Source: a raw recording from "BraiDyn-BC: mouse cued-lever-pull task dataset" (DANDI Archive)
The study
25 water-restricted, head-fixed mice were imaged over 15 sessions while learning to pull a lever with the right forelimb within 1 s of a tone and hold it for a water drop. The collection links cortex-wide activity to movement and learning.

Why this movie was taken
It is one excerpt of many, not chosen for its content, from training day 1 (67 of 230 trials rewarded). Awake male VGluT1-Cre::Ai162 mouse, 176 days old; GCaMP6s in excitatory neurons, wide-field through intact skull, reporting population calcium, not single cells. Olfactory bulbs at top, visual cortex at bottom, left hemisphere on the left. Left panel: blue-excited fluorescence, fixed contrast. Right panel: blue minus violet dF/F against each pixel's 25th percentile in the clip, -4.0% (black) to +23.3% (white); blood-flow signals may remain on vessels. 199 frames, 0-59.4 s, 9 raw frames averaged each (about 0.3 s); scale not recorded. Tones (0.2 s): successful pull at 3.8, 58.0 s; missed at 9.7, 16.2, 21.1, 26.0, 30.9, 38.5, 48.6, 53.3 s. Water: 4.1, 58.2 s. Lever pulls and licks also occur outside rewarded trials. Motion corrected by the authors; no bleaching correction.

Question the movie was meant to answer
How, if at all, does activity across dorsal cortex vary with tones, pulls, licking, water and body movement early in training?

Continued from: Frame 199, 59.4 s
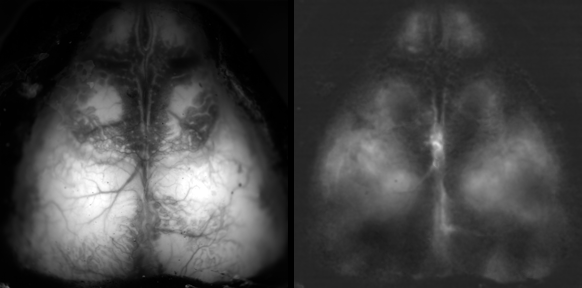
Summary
Excitatory populations in dorsal cortex share drive within networks that alternate over about a second, largely matched between hemispheres. In the clearest sequence, anterolateral frontal cortex fires first, then somatosensory cortex takes over, probably as motor output brings body feedback. This handover followed the rewarded pull (3.9-6.9 s), recurred without reward (20.7-21.6, 27.6-28.8, 44.7-45.9 s), was weak at 41.1-41.7 s, and returned with the second reward (57.9-59.4 s). It was not universal: visual, retrosplenial and somatosensory cortex rose without a frontal lead at 53.4 s, and frontal cortex was only moderately active at 33.9 s.

Between these episodes, often when the mouse was still, retrosplenial and visual cortex, sometimes with frontal cortex, rose while somatosensory cortex was low (15.6, 25.8, 32.7-33.0, 57.0 s), resembling a quiet-state network. Near-global lulls (29.7, 56.4 s) separated some episodes. Several collapses were faster than GCaMP6s clearance (PMC4177405), so besides an abrupt end of firing, blood-flow or movement residue must shape them. The olfactory bulbs trailed the somatosensory phase.

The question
The movie answers much of it. Activity followed the mouse's actions more than tones or water. Of ten large frontal peaks, seven came within about 0.6 s of recorded licks or lever contacts. The medial somatosensory islands followed the load-sensor body movement (r = 0.88 over 2 s bins), whereas frontal cortex did not (r = 0.30). Missed tones followed within 0.6 s by licking (9.7, 16.2, 53.3 s) came with broad activation; those at 26.0, 30.9 and 38.5 s did not. The 48.6 s tone coincided with a brief frontal and right visual rise, and the burst at 21.1 s began before the sound. Pulls without tone, licks or water (42.5, 44.7 s) gave strong frontal activity. The midline vessel signal rose with licking (9.6% against 1.4%), also in three other recordings, so it is a movement or blood residue. Only two rewards occurred, with tone, pull, licking and water tightly packed, so these cannot be separated; one session cannot show learning.

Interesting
1. The olfactory bulbs followed the somatosensory islands by 0.3-0.6 s (r = 0.82), and did so in two other sessions of this mouse. Movement or arousal may engage sniffing after a delay. Confidence is high in the pattern and low in the cause. Recording respiration and blocking the nostrils would test it.

2. Large frontal bursts at 20.7-21.0, 24.6 and 51.6-51.9 s had no recorded lick or pull, the last two with the mouse almost still. On training days 2 and 5 of the same mouse, 22 of 23 large frontal peaks lay near a contact. Unrecorded jaw or whisker movement, planning without action, or abnormal synchronous events known from some other GCaMP6 lines (PMC5604087) could explain them. Confidence is high in the bursts and low in the cause. Face video, muscle recording and local field potentials would test it.

3. Right visual cortex repeatedly exceeded left (14.1, 26.1, 33.0, 43.8 s), although left was the stronger at 49.8 s. Unequal light, left-eye movements or uneven excitability could explain it. Confidence in the bias is moderate. Eye tracking, darkness and retinotopic mapping would separate these.

